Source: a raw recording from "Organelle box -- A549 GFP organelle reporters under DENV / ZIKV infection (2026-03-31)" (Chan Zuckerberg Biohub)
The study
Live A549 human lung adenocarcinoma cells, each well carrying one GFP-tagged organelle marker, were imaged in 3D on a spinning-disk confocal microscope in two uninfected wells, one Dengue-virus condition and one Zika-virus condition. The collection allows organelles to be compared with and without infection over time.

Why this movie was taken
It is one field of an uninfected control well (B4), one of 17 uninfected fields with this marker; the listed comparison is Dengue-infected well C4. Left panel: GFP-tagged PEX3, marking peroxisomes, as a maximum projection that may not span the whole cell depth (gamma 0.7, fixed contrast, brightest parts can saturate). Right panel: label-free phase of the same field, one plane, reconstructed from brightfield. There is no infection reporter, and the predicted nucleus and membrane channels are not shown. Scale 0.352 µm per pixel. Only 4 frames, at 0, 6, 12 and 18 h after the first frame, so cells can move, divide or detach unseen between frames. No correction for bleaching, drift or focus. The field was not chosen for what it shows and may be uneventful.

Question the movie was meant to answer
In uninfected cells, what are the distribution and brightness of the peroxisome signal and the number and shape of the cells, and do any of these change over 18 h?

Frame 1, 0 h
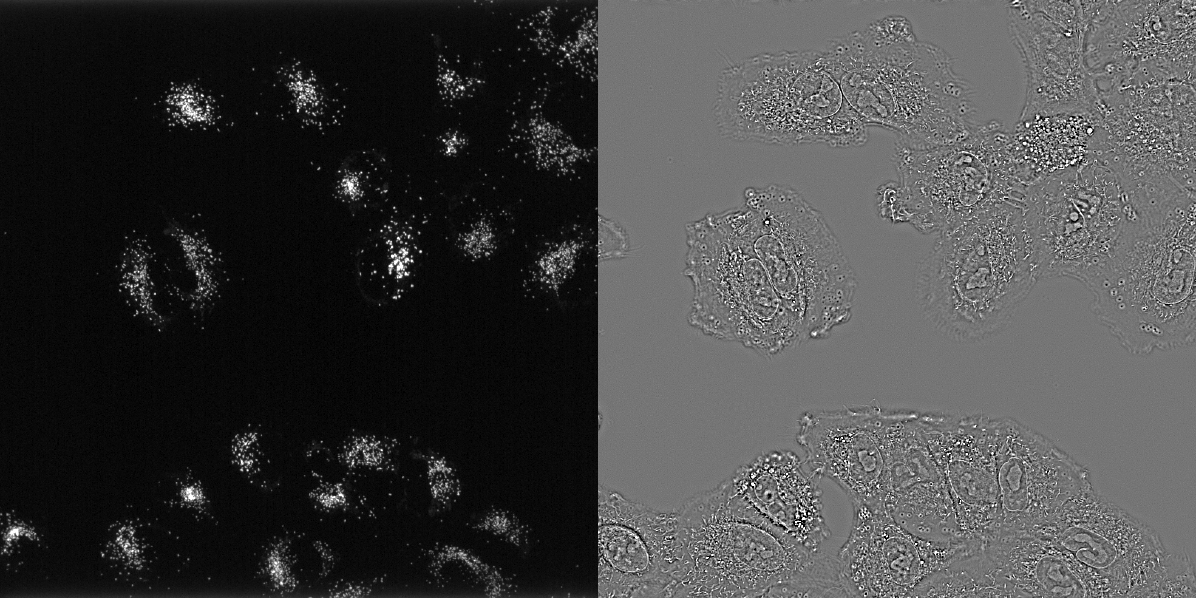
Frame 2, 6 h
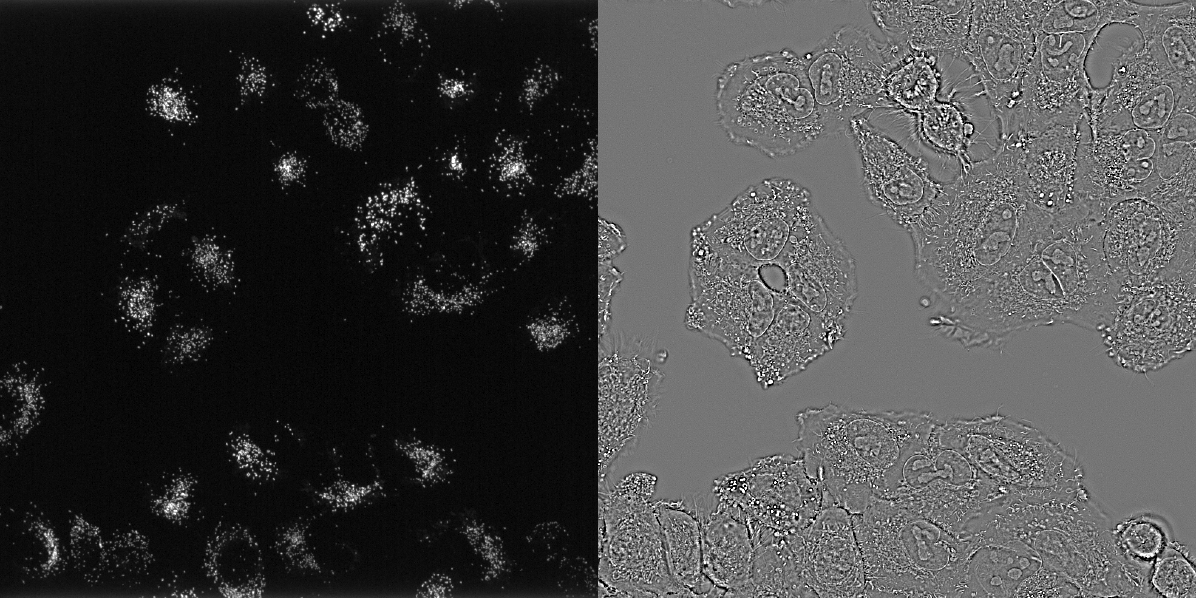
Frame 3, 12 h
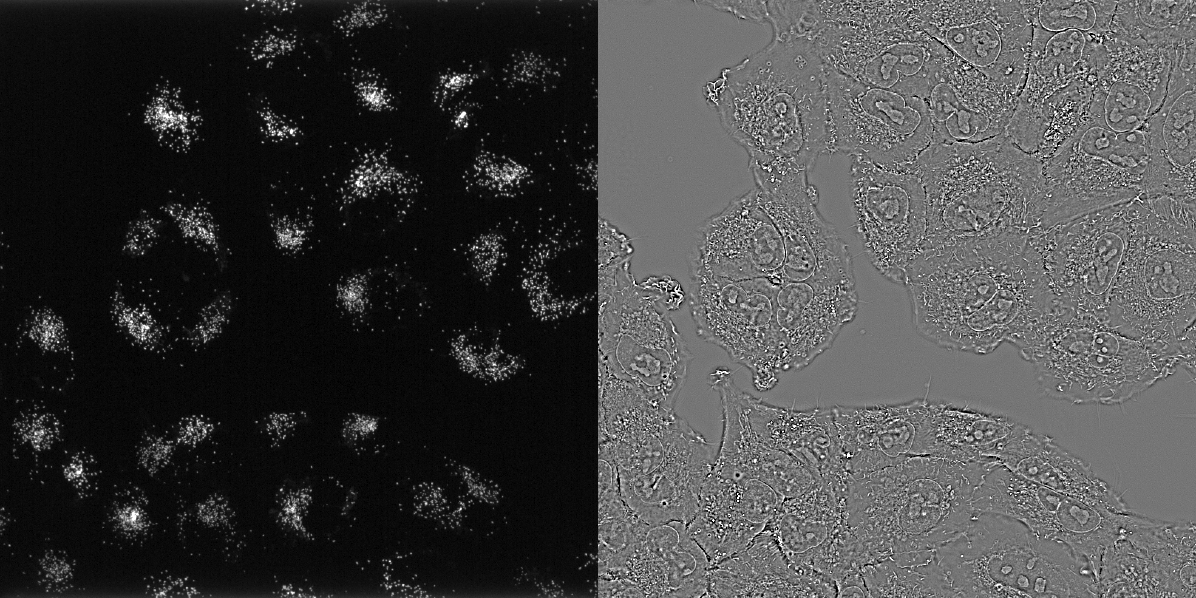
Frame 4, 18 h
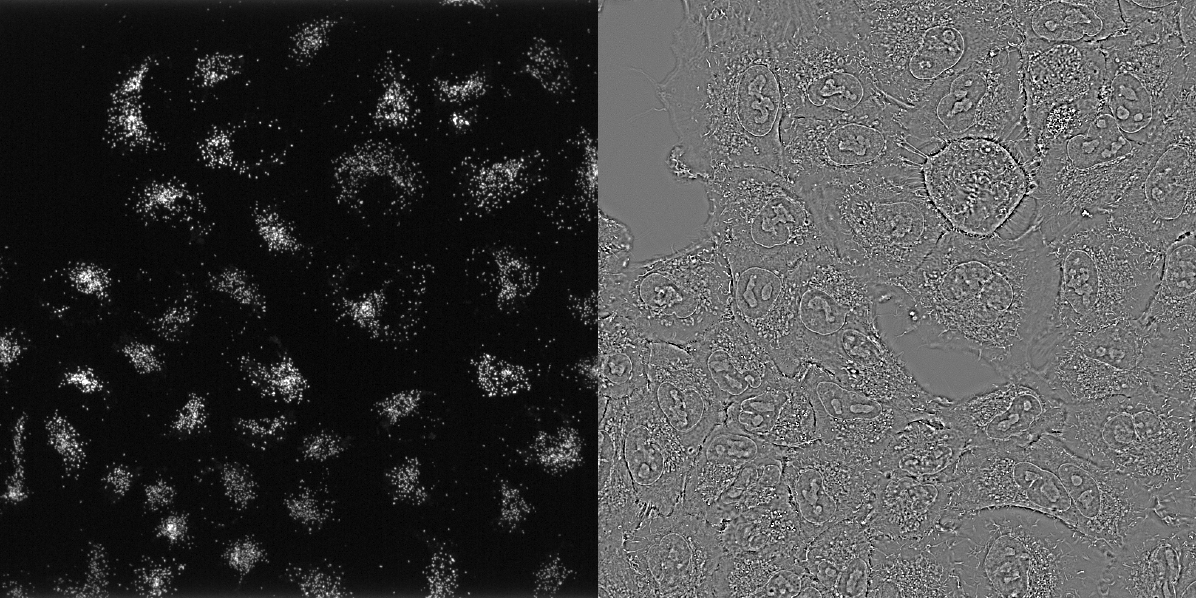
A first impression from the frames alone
Outward-facing peroxisomes appear at the two-cell stage, loosen after division, reform at the four-cell stage and vanish on merging. The notes treat the ring at 12 h as a single event. The frames show that the original pair already held its peroxisomes as two crescents on the outer sides of the apposed nuclei. After division only part of the colony faces outward, by 12 h all four populations do, and by 18 h, with neighbours on all sides, none of that ring remains. An arrangement that recurs whenever there is an inner contact and an outer free edge suggests a contact-dependent polarity cue acting through the centrosome and microtubules (inference). Nuclei pushed toward the junction, leaving organelles the outer space, would look the same.

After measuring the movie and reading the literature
Peroxisomes lean away from the neighbouring nucleus
In a small island of lung cancer cells the peroxisomes form an outer ring at 12 h, and in the wider sample they lean modestly away from the nearest neighbouring nucleus, with no difference found between cells at the free edge and cells deep in the sheet.

Two needed tests are missing or adverse. The loss on merging could not be tested, since the cells cannot be followed from 12 to 18 h; all 4 nuclei now nearest the site still have peroxisomes facing away from their closest neighbour. And no marker shows centrosome, microtubules or junctions, so any cause is inference.

What is seen is one island. Peroxisomes lie within 46 degrees of outward in 1 of 2 cells at 0 h, 3 of 4 at 6 h and 4 of 4 at 12 h. A second pair in the same field is clearly outward in 2 of 2. At 12 h the excess over available cytoplasm is modest, and at 6 h only 1 of 4 cells shows any.

The first reader proposed a contact cue aimed at the free edge, refuted if edge and interior cells do not differ. I found no difference. Peroxisomes lean away from the nearest nucleus in 198 of 261 measurements from six movies, or 95 of 126 with one frame per field (75%, against 64% when the fluorescence is displaced). The interior count is 68 of 88, or 19 of 26 with one frame per field, where the excess is only 1.7 null SD. Edge minus interior is -0.02, null 0.03 +/- 0.15, so power is low.

My first edge measure, direction to the nearest gap, was poor: it missed the clean pair. The mean direction to free space recovers planted clusters and gives 93 of 143 cells outward (65%, null 57%); cosine 0.18 against 0.10 +/- 0.06. Uninfected edge cells give 24 of 35. A small edge effect is therefore not excluded, but not established.

The likeliest account, about 50%, is geometry: the nucleus is displaced to the junction and peroxisomes occupy the cell's middle. In 10 of 12 colony and pair cells peroxisomes are closer to the estimated cell centroid than the nucleus is. In the wider sample this holds in only 76 of 261, although territories built around nuclei bias that test against it. So it explains this island and is unproved beyond it. Division may contribute: peroxisomes gather at spindle poles (PMC2633614), but the ring is tidier at 12 h than 6 h. One Dengue-well pair keeps opposed crescents from 6 to 18 h beside neighbours.

Maximum projection cannot create a sideways offset but may omit peroxisomes over nuclei. Marking was not blind, cells recur, and there are two uninfected wells.

The record has no paper. The nearest opened work reports off-centre centrosomes facing the free edge in outer neural crest cells (PMC2913244); the cited cadherin paper was unavailable. What remains new is a modest count for peroxisomes, an ordinary case of organelle positioning.

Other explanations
1. Contact cue through the centrosome pointing organelles at the free edge (first reader), about 15%. For: 12 h ring, second pair, and a slight free-edge lean. Using the mean direction to all free space within 110 px, 93 of 143 cells point outward (65%, null 57%); cosine 0.18 against 0.10 +/- 0.06. Uninfected edge cells, one frame per field: 24 of 35, 0.28 against 0.15 +/- 0.12. Against: these excesses are 1-2 null SD, and the neighbour bias does not differ between edge and interior. A small edge effect is not excluded. Centrosome, microtubules and cadherin are all untested. A contact cue that moves the nucleus would merge with the best explanation.
2. Left over from division, about 15%. For: peroxisomes gather at spindle poles (PMC2633614); one late-division cell in other2 has them outside both nuclear masses; two cells became four between 0 and 6 h. Against: tidier at 12 h than at 6 h; the Dengue-well pair lasts 12 h.
3. Chance or marking bias, about 20% (with unlisted causes). One colony chosen by eye; both-outward pairs exceed null only by about 2 SD (edge 9 of 20, null 0.22 +/- 0.11; interior 14 of 27, null 0.31 +/- 0.11).
4. Image artefact: unlikely; discrete puncta beside phase-visible nuclei, but missing depth is untested.

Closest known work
Nearest opened: PMC2913244. In neural crest clusters only outer cells have off-centre centrosomes and microtubules growing to the free edge (data not shown there); N-cadherin contacts polarise Rac1 outward. Same: radial polarity of small groups. Differs: centrosome and Rac1, not peroxisomes; here I found no edge-interior difference. It cites Dupin et al. 2009, 'Classical cadherins control nucleus and centrosome position and cell polarity', by title the closest; my guessed id was not in the open collection, so it is unread.
PMC2633614 (opened): peroxisomes cluster at spindle poles in HEK293 and HeLa. Same organelle; mitosis only.
PMC5888202 (opened): peroxisome distribution depends on microtubules and motors; COS-7 peroxisomes usually uniform.
PMC6131553 (opened): nucleus-to-Golgi axis follows migration in confluent keratinocytes.
PMC6527183 (opened): nucleus, centrosome and cell centroid compared in endothelial cells, for left-right bias.
PMC10511242 (search result only): cell doublets, about force.
Left as new: only a count of peroxisome direction against neighbour and edge in A549 cells.

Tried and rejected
Nearest-free-edge direction: no effect (0.03 against 0.02 +/- 0.04), but it also missed the clean second pair (0.39 and -0.06) because the nearest edge lies sideways, so it is a poor test. Replaced by the mean direction to free space, with a planted-cluster control recovered at 0.998 in 151 cells; this is undefined for 5 of 12 colony/pair cells, surrounded by free space on all sides. Point nuclei split by nearest distance misjudge elongated touching nuclei (2 of 12 colony/pair cells come out inward), so ellipses were used there, but not for the wider sample. Raw neighbour cosines are positive even with displaced GFP, so only the excess counts. My general claim that peroxisomes, not nuclei, are central failed in the wider sample (76 of 261). Nuclei were marked after I had seen overlays, not blind. Search budget ran out. Cadherin, centrosome, nocodazole and micropattern tests cannot be run on these data.

